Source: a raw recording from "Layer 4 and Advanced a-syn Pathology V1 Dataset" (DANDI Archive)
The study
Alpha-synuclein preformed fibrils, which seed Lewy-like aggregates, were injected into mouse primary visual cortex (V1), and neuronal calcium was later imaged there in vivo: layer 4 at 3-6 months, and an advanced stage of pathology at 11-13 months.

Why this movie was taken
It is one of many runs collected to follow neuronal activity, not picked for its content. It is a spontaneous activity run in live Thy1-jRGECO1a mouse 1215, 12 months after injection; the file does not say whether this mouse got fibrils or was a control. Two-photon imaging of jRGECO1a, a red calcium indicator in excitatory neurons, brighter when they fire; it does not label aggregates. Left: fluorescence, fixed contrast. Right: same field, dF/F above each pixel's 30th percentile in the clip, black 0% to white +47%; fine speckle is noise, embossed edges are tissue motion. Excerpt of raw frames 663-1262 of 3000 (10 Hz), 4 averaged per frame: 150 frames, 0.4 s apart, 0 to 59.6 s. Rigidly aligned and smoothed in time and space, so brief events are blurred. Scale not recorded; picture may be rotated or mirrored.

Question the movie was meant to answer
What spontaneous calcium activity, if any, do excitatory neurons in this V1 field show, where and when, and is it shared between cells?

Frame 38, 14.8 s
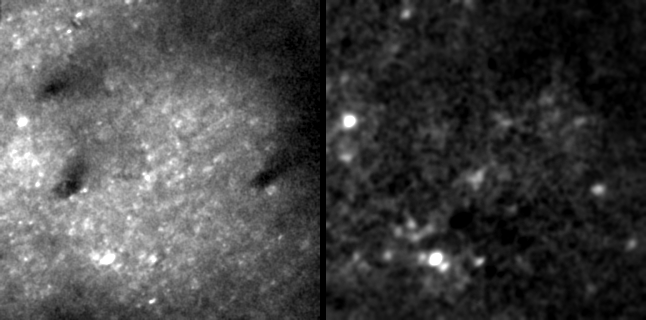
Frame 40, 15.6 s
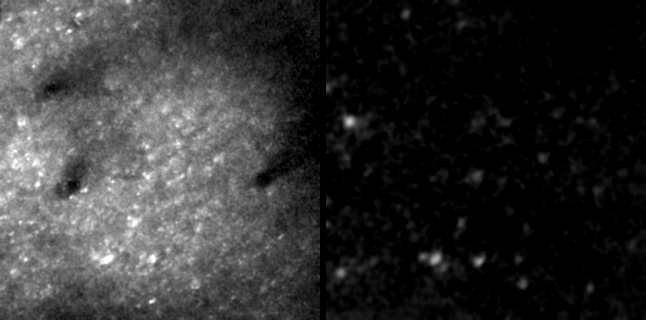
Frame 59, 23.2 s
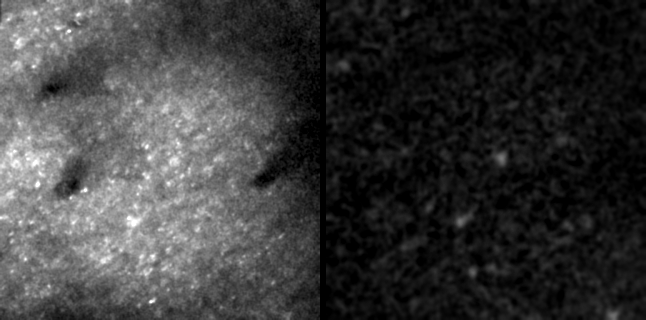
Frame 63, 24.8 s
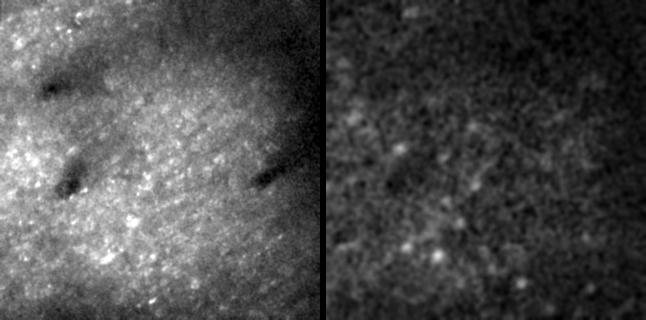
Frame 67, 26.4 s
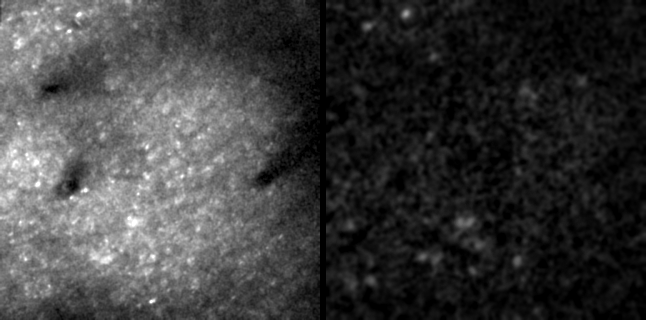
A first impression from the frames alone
A core set of separated neurons seems to recur: the tail of the 12 s event resembles the final event, and part of the set joins the 25 s event. Seen: four sites raised at 14.8-15.2 s (bright lower soma, tapered mid-field body, far-vessel body, upper-edge body) match the positions of four raised sites at 59.6 s, about 45 s later. At 24.8-25.2 s the lower soma, a mid-field body at or very near the same place and, weakly, the upper-edge body are raised again. The notes treat these as separate recruitments. Between these times the lower soma and the mid-field body are mostly dark. Inference: a stable subset of excitatory cells, perhaps linked by recurrent connections or common input, may be recruited preferentially in strong active states. Other cells, such as the round mid-field soma, take part more in small events. Similar focal positions at 14.8 and 59.6 s could expose the same cells, but 15.2 and 25.2 s are in a steady plane.

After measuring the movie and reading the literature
Partly the same neurons join three brief surges
In one minute of spontaneous activity in one mouse's visual cortex, three brief surges shared some active cell sites (4 of 133 candidate sites in all three, against 0.2 expected by chance), but most sites changed, and the animal may simply have been moving or aroused each time.

What cannot be tested comes first. The full raw run, a z-stack, behaviour and the same cells in another run were not available, so neither cause nor wiring is tested. There are three strong events in one field of one mouse, and the last is cut off by the end of the clip.

What is seen: excitatory cells brightened together after a large tissue displacement at 12-13.6 s, at about 25 s, and in the last second. The four bodies named by the first reader are all raised at 14.4-15.2 s and at 59.2-59.6 s, one of them weakly. At least three are jointly raised only in the three events.

The similarity extends over the field. Event maps correlate 0.22-0.29, against 0 +/- 0.023 when one is displaced, and separate baselines keep this at 0.18-0.31. Among 133 candidate sites chosen only from other times, overlaps are 5, 5 and 10, against 1.5, 1.7 and 2.8 expected; four sites join all three events, against 0.24. Allowing for each site's general activity does not remove it.

This is partial reuse, not a fixed core. Of 11, 18 and 21 active sites, most differ between events, and the four common sites are not the four named ones. Two named bodies are composite, and part of each changes between events. A first test with sites chosen partly from the events was marginal.

Focus is the main artefact. The three events share a slight displacement, so the plane was not quite steady. Frames near 43.8 s at similar displacement show weaker similarity to the 25 and 59 s events and almost none to 14.8 s; stability-matched frames average about zero. Focus alone is unlikely, but some diffuse similarity outside active sites remains. The contrast between onset and tail at 12 s is confounded by focus. The tail is not plain decay, since the lower and mid sites rise at about 14 s.

Another field of this mouse gave one resembling pair of events, significant with the larger site pool but not with the stricter one. Neither of two other mice gave a comparable pair.

The likeliest cause, an inference, is a recurring behavioural or arousal state driving responsive cells. The nearest paper opened, PMC8376248, already reports spontaneous V1 ensembles that recur with partial turnover; movement-linked recruitment is also published. Only the setting is new, and since the mouse's injection is unknown, nothing can be said about synuclein.

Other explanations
1. Shared focal displacement exposing the same bodies (about 15% as main cause). For: the three events lie at similar points on the displacement axis (0.45, 0.57, 0.40; about 0 at 29-36 s), so 'steady plane' is too strong; frames near 43.8 s, at 0.37-0.49 on that axis, show site correlation 0.22-0.24 with the 25 and 59 s events. Against: those frames correlate only 0.06 with 14.8 s; stability-matched frames average about 0.

2. A few generally active cells (about 10% as main cause). For: far-vessel fires at other times. Against: activity weighting leaves 3 of 3 pairs significant.

3. Recurrently connected stable ensemble (about 20%). For: recurrence. Against: high turnover; nothing separates wiring from common input.

4. Neighbouring cells mistaken for the same (about 20% for lower and mid, about 5% for far and upper). For: centroid shift and separate parts. Against: one part of each is active in all three events.

5. Calcium decay of the 12 s event (about 5%). Against: lower and mid sites rise at 14.0-14.4 s; published half-decay in this line is 0.11-0.18 s.

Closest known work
Nearest: PMC8376248 (passages read). Two-photon imaging of L2/3 V1 in awake mice: spontaneous coactive sets recur beyond circular-shift surrogates, and many persist for weeks with partial turnover. Same: partly repeated sets in spontaneous V1 activity. Differs: GCaMP mice, segmented cells, many events, long recordings. What is left as new here is only another setting: an aged Thy1-jRGECO1a mouse from a fibril study, injection unknown.

PMC9512619 (passages read): filmed spontaneous fidgets evoke stereotyped responses in visual cortex, about 47% of cells active, phasic or depressed. Same: a non-visual event recruits a subset. Differs: behaviour recorded, trial-averaged, and fidgets caused no additional translational brain motion.

PMC8643497 (passages read): striatal fibril seeding, S1 at 9 months; more spontaneous activity and higher pairwise correlation during whisking, not when stationary. Differs: region, injection site, indicator, known groups; no recurring-set analysis in the passages read.

PMC6181368 (passages read): indicator kinetics, used as a control. PMC11015011 and PMC10275485 (openings only): V1 ensembles, pattern completion.

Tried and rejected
Processing: the frames are 4-frame averages, 1-2-1 smoothed, aligned and baseline-subtracted. Temporal smoothing joins neighbouring frames (so f149 and f150 are not independent) but cannot link events 10-45 s apart. A common baseline could create similarity, but separate baselines keep it. Rigid alignment leaves <=0.3 px at the compared frames. Focus is only partly excluded. The excerpt supplies only three strong events and truncates one. Single-plane imaging and 2 px smoothing can merge neighbouring cells.

Brightness, shift and displacement regression raised the similarity (0.35, 0.40, 0.33) but also raised motion-frame similarity (13 s vs 59.6 s to 0.33), so it is not clean evidence.

'Tail recurs, onset does not': 12.0/59.6 s r=0.10 and 12.0/14.8 s 0.03, but focal position differs (0.90 against 0.40-0.45) and in the independent pool 12.0/59.6 s reaches 0.27. Rejected as a biological contrast.

Circular shifts gave p<=0.001 for pairs but about 0.05-0.07 for triples, and remove the shared rise. A conjunction test with only the 25 s map shifted gave 16 blobs against mean 3.5, maximum 12.

Not possible here: all 3000 raw frames, proper neuropil-corrected segmentation, a z-stack, behaviour, the same cells in other runs. Checks (syntax) and 29 (memory, after its baseline result) failed and were rerun as 12 and 30.

